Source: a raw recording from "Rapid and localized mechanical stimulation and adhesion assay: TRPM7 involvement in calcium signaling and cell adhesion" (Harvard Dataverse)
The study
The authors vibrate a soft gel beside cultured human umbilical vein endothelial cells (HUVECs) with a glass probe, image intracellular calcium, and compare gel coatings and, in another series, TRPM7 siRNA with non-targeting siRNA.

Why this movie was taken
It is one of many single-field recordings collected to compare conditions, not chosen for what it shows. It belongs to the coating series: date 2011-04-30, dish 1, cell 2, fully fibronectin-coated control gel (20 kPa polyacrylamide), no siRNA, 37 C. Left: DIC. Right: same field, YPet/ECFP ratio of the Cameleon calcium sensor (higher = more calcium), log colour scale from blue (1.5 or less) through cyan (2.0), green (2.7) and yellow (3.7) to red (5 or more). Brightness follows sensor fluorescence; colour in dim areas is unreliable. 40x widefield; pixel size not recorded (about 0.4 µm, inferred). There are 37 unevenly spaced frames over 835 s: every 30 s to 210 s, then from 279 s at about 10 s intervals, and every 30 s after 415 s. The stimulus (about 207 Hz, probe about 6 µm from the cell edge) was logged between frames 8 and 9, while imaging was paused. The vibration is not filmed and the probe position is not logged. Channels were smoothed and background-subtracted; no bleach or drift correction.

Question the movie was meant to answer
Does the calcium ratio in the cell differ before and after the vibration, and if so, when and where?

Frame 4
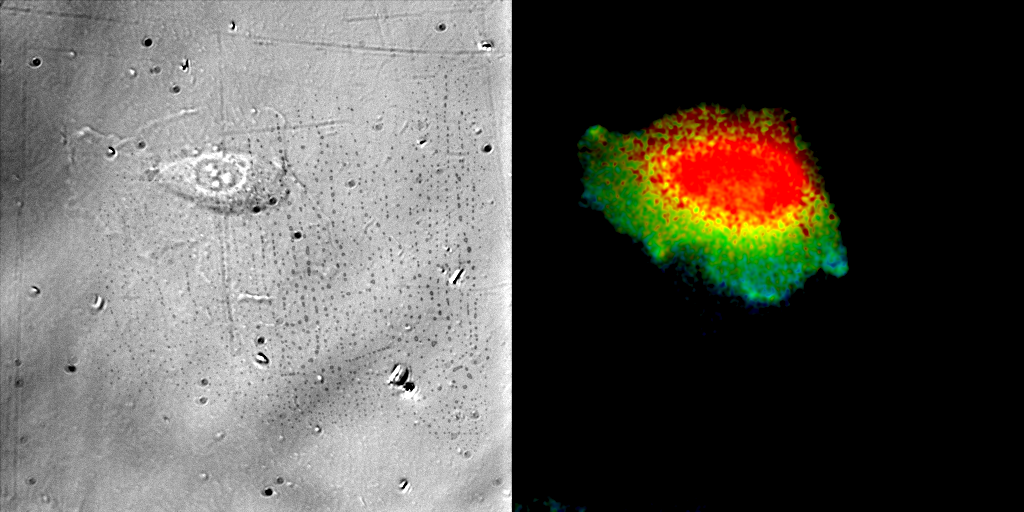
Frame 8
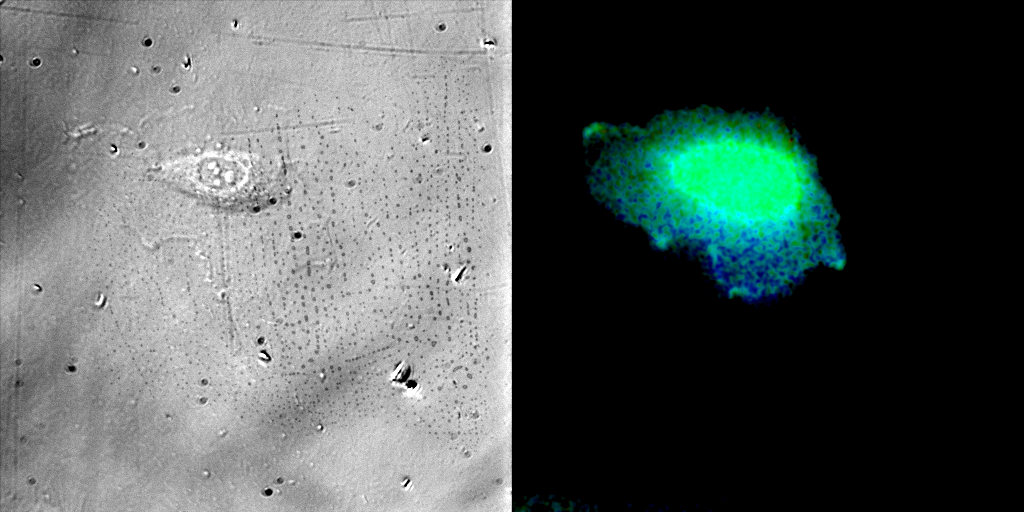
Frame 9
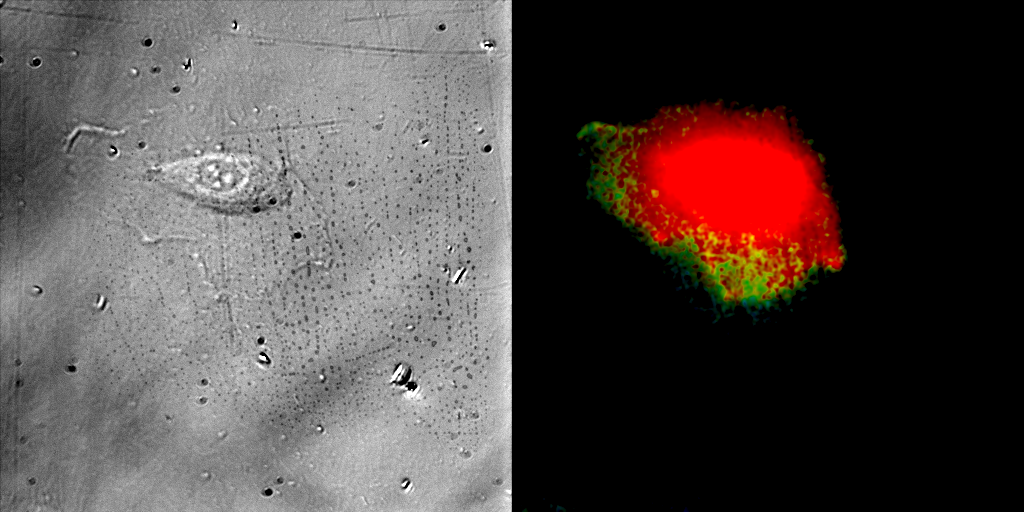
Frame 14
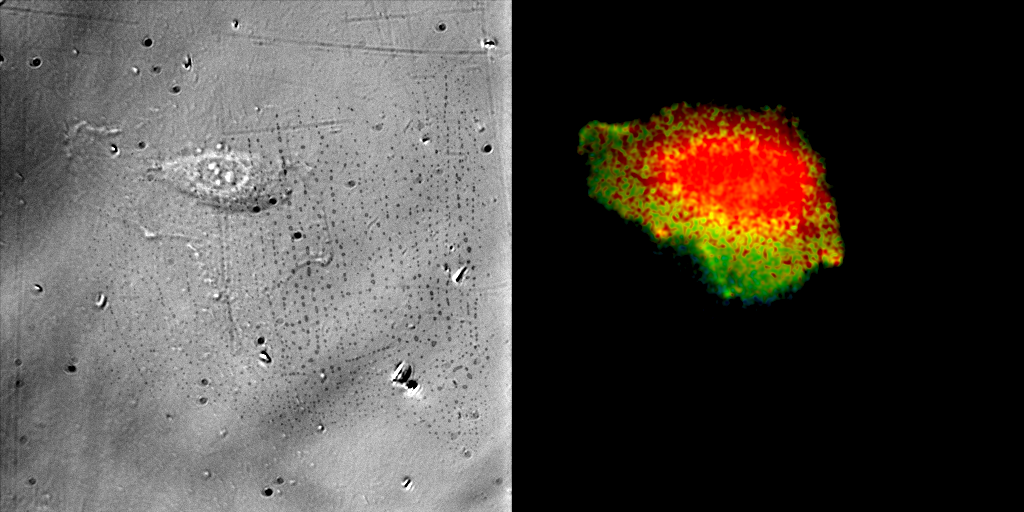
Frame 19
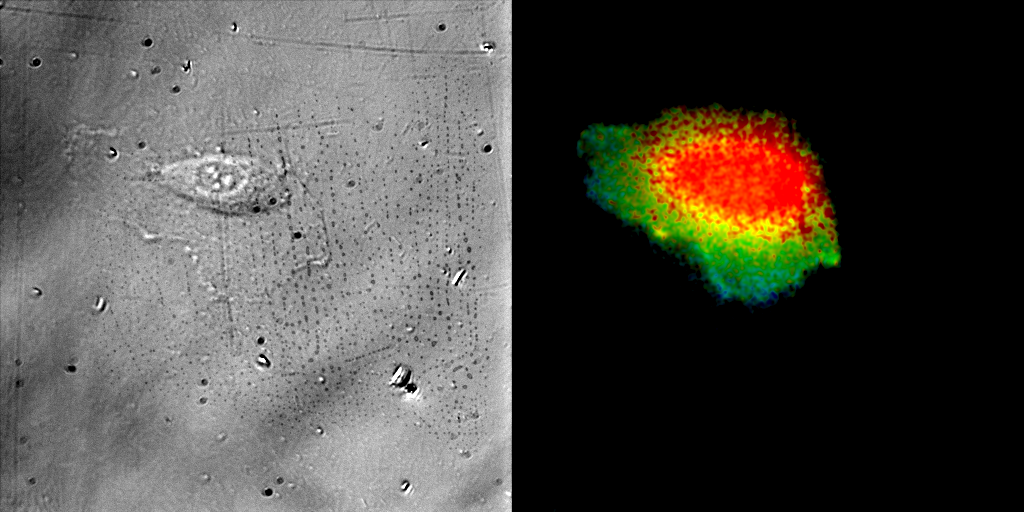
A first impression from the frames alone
From the same in-range ratio, the same cell clears calcium many times more slowly after vibration. Seen: the body drops from about 4.8 to 2.2 in one interval (about 30 s by schedule) after the unprompted rise. After vibration it sits near 4.7 for minutes, then needs about 150 s to go from 3.7 to 2.5. Both comparisons use values below the display ceiling. A higher hidden peak therefore cannot by itself explain the slow final phase, unless buffers, stores or mitochondria had been loaded. Inference: either entry or release continued through recovery, or removal was impaired (pump inhibition, mitochondrial calcium return, ATP shortage). The notes suggest a larger load as an alternative, and this within-cell comparison weakens it. The weak point is that one frame carries the first rise.

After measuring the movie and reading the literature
Calcium lingers after vibration in one cell
In one blood-vessel cell, a brief calcium rise before the gel was vibrated was gone within one 30-second step, but after the vibration the same cell needed about five minutes to come down from a closely similar calcium pattern.

What cannot be tested comes first. This is one cell and one pre-stimulus rise caught in one frame; no blocker, calcium-free medium, dye test or raw channel exists for it. The slow recovery is seen; its cause is inferred. It recurs in 0 of 2 other large responders.

Before vibration the cell shows one large whole-cell calcium rise, in frame 4. One scheduled 30 s step later it is at baseline everywhere. After vibration the body is clipped until 315 s, stays near 4.7 to about 475 s and reaches 2.5 at 745 s. The reader's body comparison is partly clipped, so I repeated it in pixels that stay in range: 2.98 falls to 1.92 in one step before vibration, but is re-crossed about 405 s and still 2.86 at 445 s afterwards. The 445 s map closely resembles frame 4. Effective time constants are at most about 8 s, if the fall began at frame 4, against 130-260 s.

Could processing produce this? The movie is a smoothed, background-subtracted, projected widefield display on a clipped colour scale. Clipping hides the true peak and may flatten the body, and widefield thickness affects regional values. Comparing never-clipped pixels with themselves avoids most of this, and an 8% baseline shift is too small. Sparse 30 s sampling limits the first event to bounds. Frame 4's graded map argues against a gain fault, but the field changed then: off-cell DIC correlation is the lowest of the movie and an edge patch dimmed. The rise may not have been spontaneous.

Why slow? The post-stimulus fall has two phases, favoured over one in 5 of 5 overlapping regions, with an abrupt slowing around 335-345 s. Removal balanced by continuing entry, leak or return from stores or mitochondria explains this more easily than weak pumps. Against my reading, the early phase, averaged over 30 s, is slower than the minimum after frame 4 (0.029 against 0.035 per second), so impaired removal stays open. Margin retraction and a late knob leave mild injury open too; no sensor loss was seen.

Vibration alone does not slow clearance: one same-day, same-coating cell decays in about 6.5 s, and a low-fibronectin cell in about 13 s. Three other opened cells barely respond.

The source paper reports peak amplitudes only. The nearest opened work, by the same group, shows that global vibration responses need extracellular calcium and stores, which fits a peak and plateau. What remains new is a single within-cell comparison of familiar behaviour.

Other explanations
1. Return from mitochondria or other buffers filled during the clipped peak as the main source (about 0.3; part of the best explanation). For: core clipped 279-315 s, then fast fall and long plateau. No test available.
2. Small resealing membrane leak as the main source (about 0.2; also part of it). For: margin retraction, a bleb-like knob at the right tip in frames 33-37. Against: no visible sensor loss, near-full recovery. No dye test.
3. Impaired removal (about 0.2, raised after). For: slow late fall everywhere, and even the early phase is slower than the minimum after frame 4. Against: the abrupt two-phase fall.
4. Display, camera or sensor compression or bleaching as the whole cause (about 0.05). It could flatten the body plateau (core centres 0.1-0.2 below their rim). It does not explain never-clipped pixels compared with themselves, and an 8% shift is too small.
5. Frame 4 is an acquisition fault (about 0.05). Against: graded, plateau-like map. For: one frame only, and the field changed at that moment.
6. Frame 4 was mechanically prompted or followed a bump or refocus. Off-cell DIC correlation is 0.39 between frames 3 and 4, the lowest of 36 steps (stimulus step 0.54), with lasting change, and the edge patch dims then. 'Unprompted' is unproven; the clearance comparison stands.

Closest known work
Nearest opened: PMC3203865 (by keyword): same group, HUVECs, Cameleon, gel vibration. Global responses need extracellular calcium (EGTA, Gd3+, streptomycin) and PLC/ER stores (thapsigargin, U73122). Same: whole-cell rise and entry-plus-store logic. Differs: passages read score global/local/none, not decay. Left as new: only the matched-level before/after comparison within one cell (n=1).
PMC4422584 (opened): source paper, amplitudes only.
PMC8058710 (by keyword): impulsive force on HEK293T cells; large fast rises accompany propidium uptake, milder ones do not; spread area falls afterwards. Differs: cell type, stimulus, no matched-level clearance.
PMC4337650 (by keyword): laser-tweezer force in mesenchymal stem cells, ER-derived oscillations; differs in cell and kinetics.
PMC13139967 (by keyword): endothelial calcium and perforation under ultrasound; no within-cell clearance comparison in passages read.
PMC13197774 (abstract only): loss of the mitochondrial uniporter slows cytosolic clearance.
Store-operated entry as a cause of sustained calcium is established (not opened).

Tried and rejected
Frame 4 as gain or exposure fault: unlikely (graded map); the edge patch, first used as a control, proved weak because it dimmed. Focus as cause of the ratio rise: rejected, DIC change persists while the ratio returns. Clipping as whole cause: rejected with never-clipped pixels. Bleaching or baseline shift: 8% tested, too small. Sensor loss: not seen. Slow clearance as a general effect of vibration: not supported, 0 of 2. My earlier claim that the early post-stimulus fall matches the pre-stimulus minimum rate: withdrawn for 30 s averages. The constant 5.0 object in the corner of the 04-23 movie was ignored. One search returned nothing, quota used, so absence from print is weakly tested.

